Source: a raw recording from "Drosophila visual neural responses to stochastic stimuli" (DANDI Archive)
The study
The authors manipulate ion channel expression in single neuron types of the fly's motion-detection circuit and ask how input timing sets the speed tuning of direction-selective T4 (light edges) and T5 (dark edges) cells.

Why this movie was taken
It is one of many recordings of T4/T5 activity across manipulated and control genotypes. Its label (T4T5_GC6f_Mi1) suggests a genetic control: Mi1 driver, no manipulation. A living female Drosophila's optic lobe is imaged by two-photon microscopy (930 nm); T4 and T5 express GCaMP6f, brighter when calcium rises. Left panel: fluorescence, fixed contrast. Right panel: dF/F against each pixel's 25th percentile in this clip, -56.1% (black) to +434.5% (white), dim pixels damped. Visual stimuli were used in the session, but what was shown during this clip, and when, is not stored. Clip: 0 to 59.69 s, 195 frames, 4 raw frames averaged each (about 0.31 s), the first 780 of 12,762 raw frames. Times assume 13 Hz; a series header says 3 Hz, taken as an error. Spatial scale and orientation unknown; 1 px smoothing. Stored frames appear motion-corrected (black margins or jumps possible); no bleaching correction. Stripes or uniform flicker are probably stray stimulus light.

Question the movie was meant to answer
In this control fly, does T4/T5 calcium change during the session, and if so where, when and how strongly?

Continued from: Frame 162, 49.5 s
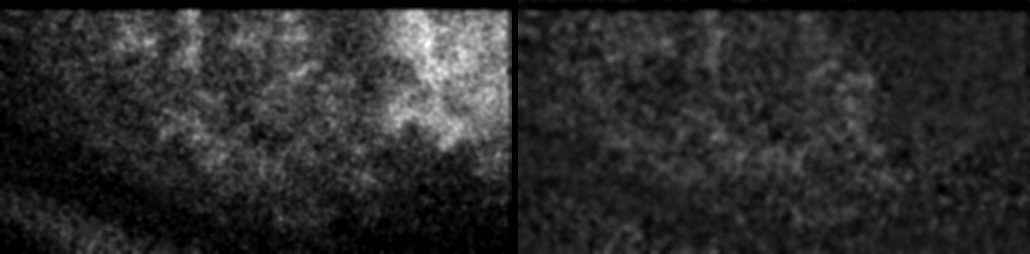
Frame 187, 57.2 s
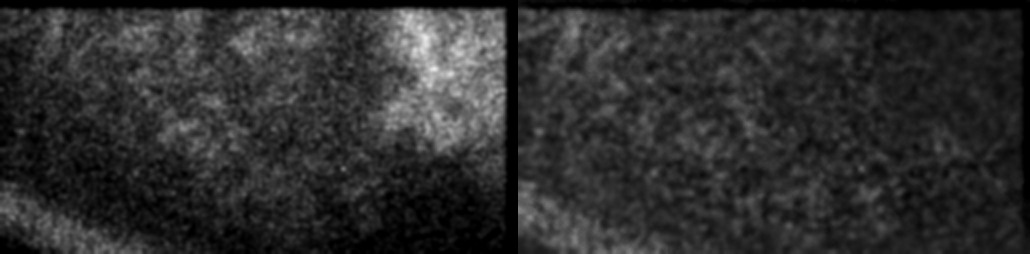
The T4/T5 population settled to rest and stayed there for most of these eight seconds. The diffuse lift left by the fourth wave fell from about 25% at 50 s to under 10% by 52 s, and no strong group response occurred. Small patches rose briefly: one beside the bright mass at 51.4 s to about 80% dF/F, and a weaker one well away from it at 54.8 s. A few processes may have been weakly active, but refocusing could do the same.

The darkest tissue returned to its level before 8 s, as it did in the other control flies, so the fourth wave, like the second, probably followed a dark edge.

A small ring below the mass, visible from about 53.5 to 56.0 s, held its place with little dF/F. It is probably a cell body with a GCaMP-poor nucleus, or a loop of processes, that drifted into plane.

From 56.6 s the marginal strip brightened, and by 57.2 s it was nearly double, while faint dF/F spread across the neuropil. The tissue shifted a little at the same time, so movement may contribute. However, the strip made the same modest rise from 8.0 s, when the mass was almost still, so weak calcium entry in its T4/T5 processes is probable.

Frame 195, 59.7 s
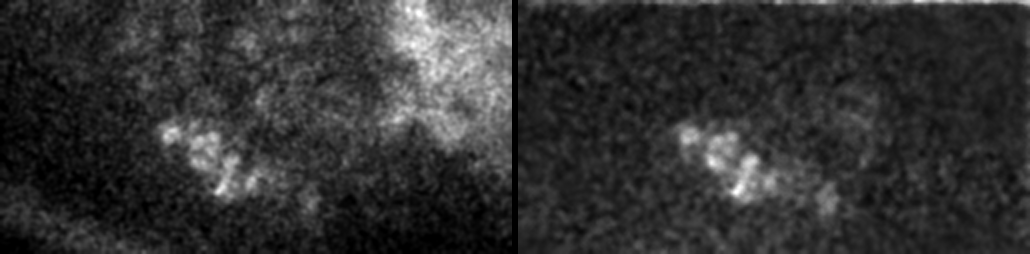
A fifth strong T4/T5 wave has begun and is still growing as the clip ends. It starts near the neuropil's free tip, where the first wave began, about 48 s after it. The neuropil was near baseline at 59.1 s. By 59.4 s two small groups of processes had risen along its margin, and by 59.7 s a chain of beads reached away from the bright mass, several-fold up in dF/F and clearly brighter in raw signal. The mass hardly moved and one of the first sites stayed bright, so neighbouring terminals or dendrites joined rather than slid into view. The direction matches the first and second waves. A faint loop nearer the mass may be joining.

Shortly before, at 57.8 s, a small pair of spots near the same margin rose to about 135% dF/F and was gone within a second, amid a weak neuropil-wide lift and a raised marginal strip. The tissue was displaced then, so this may be partly movement.

Three of the five other control flies also begin a response between 58.8 and 59.7 s, two of them about 48 s after their first. The same stimulus cycle is probably restarting. Across this minute, T4/T5 calcium rises in brief waves from near rest, with no evident sustained change.

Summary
T4 and T5 compare inputs offset in space and time and, from other work, respond selectively to moving light (T4) or dark (T5) edges (PMC7069908). In this presumed Mi1 control, the cells mostly stayed near rest. Strong responses began at 11.4, 23.4, about 33.5, 46.2 and 59.4 s, each raising beaded processes several-fold. The four complete ones were travelling waves. The first two swept from the neuropil's free tip to where the field cuts it off; the third and fourth swept back. All advanced steadily at about 40 to 45% of the field's height per second, far more than the tissue moved, and single sites stayed up for roughly 0.7 to 1 s. This is how retinotopic columns should follow a moving edge. The marginal strip joined the first and third waves, its own peak moving along it in opposite orders, but hardly joined the second or fourth. A smaller event at 39.1 s stayed local. The bright mass rose by only about 5 to 16% in raw signal.

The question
Partly answered. T4/T5 calcium changes in brief waves from near rest: at 11.4–12.9, 23.4–24.9, 33.5–35.4 and 46.2–47.4 s, with another starting at 59.4 s, each seen in raw signal and dF/F. The four complete waves reached the display ceiling of 434% dF/F. Frames at 0.0, 22.8 and 45.5 s show near-resting calcium. After the second and fourth waves, average neuropil dF/F stayed at about 35 to 50% for one to three seconds before fading; movement may contribute, especially after the second. I saw no sustained rise. All five other control flies viewed responded near 10–12 and 33–34 s, and four of five near 23–24 and 45–47 s, so the waves follow a shared stimulus timetable. The stimulus itself is not stored, the layer is unknown, and the clip covers only 6% of the recording, so session-long change and direction tuning cannot be judged.

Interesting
1. The waves reversed direction between the first pair and the second pair, and a fifth started at the first one's site 48 s later. An edge probably crossed the view one way twice, then back twice, before the cycle restarted. Confidence: high for the sweeps and their reversal, moderate for the cycle. Test: align all 12,762 frames with stimulus logs, reverse the edge and change its speed; the sweep should reverse and scale.

2. The marginal strip brightened strongly only with the first and third waves. The background glow was higher after these and lower after the second and fourth, here and in the other flies, which suggests light edges alternating with dark ones. The strip may then be a T4-only compartment such as medulla layer 10, where T4 dendrites lie (PMC6338461), while the neuropil carries both types. Confidence: high that the strip was selective, moderate for edge polarity, low for its identity. Test: present light and dark edges separately, with a T4-only or T5-only driver and a z-stack.

3. Opposite sweeps used overlapping tissue, though the third and fourth ran nearer the bright mass where they entered. In the lobula plate, opposite directions should occupy different layers (PMC5582866). Confidence: low that the bands are layers. Test: repeat each direction many times and map the preferred direction of each process.

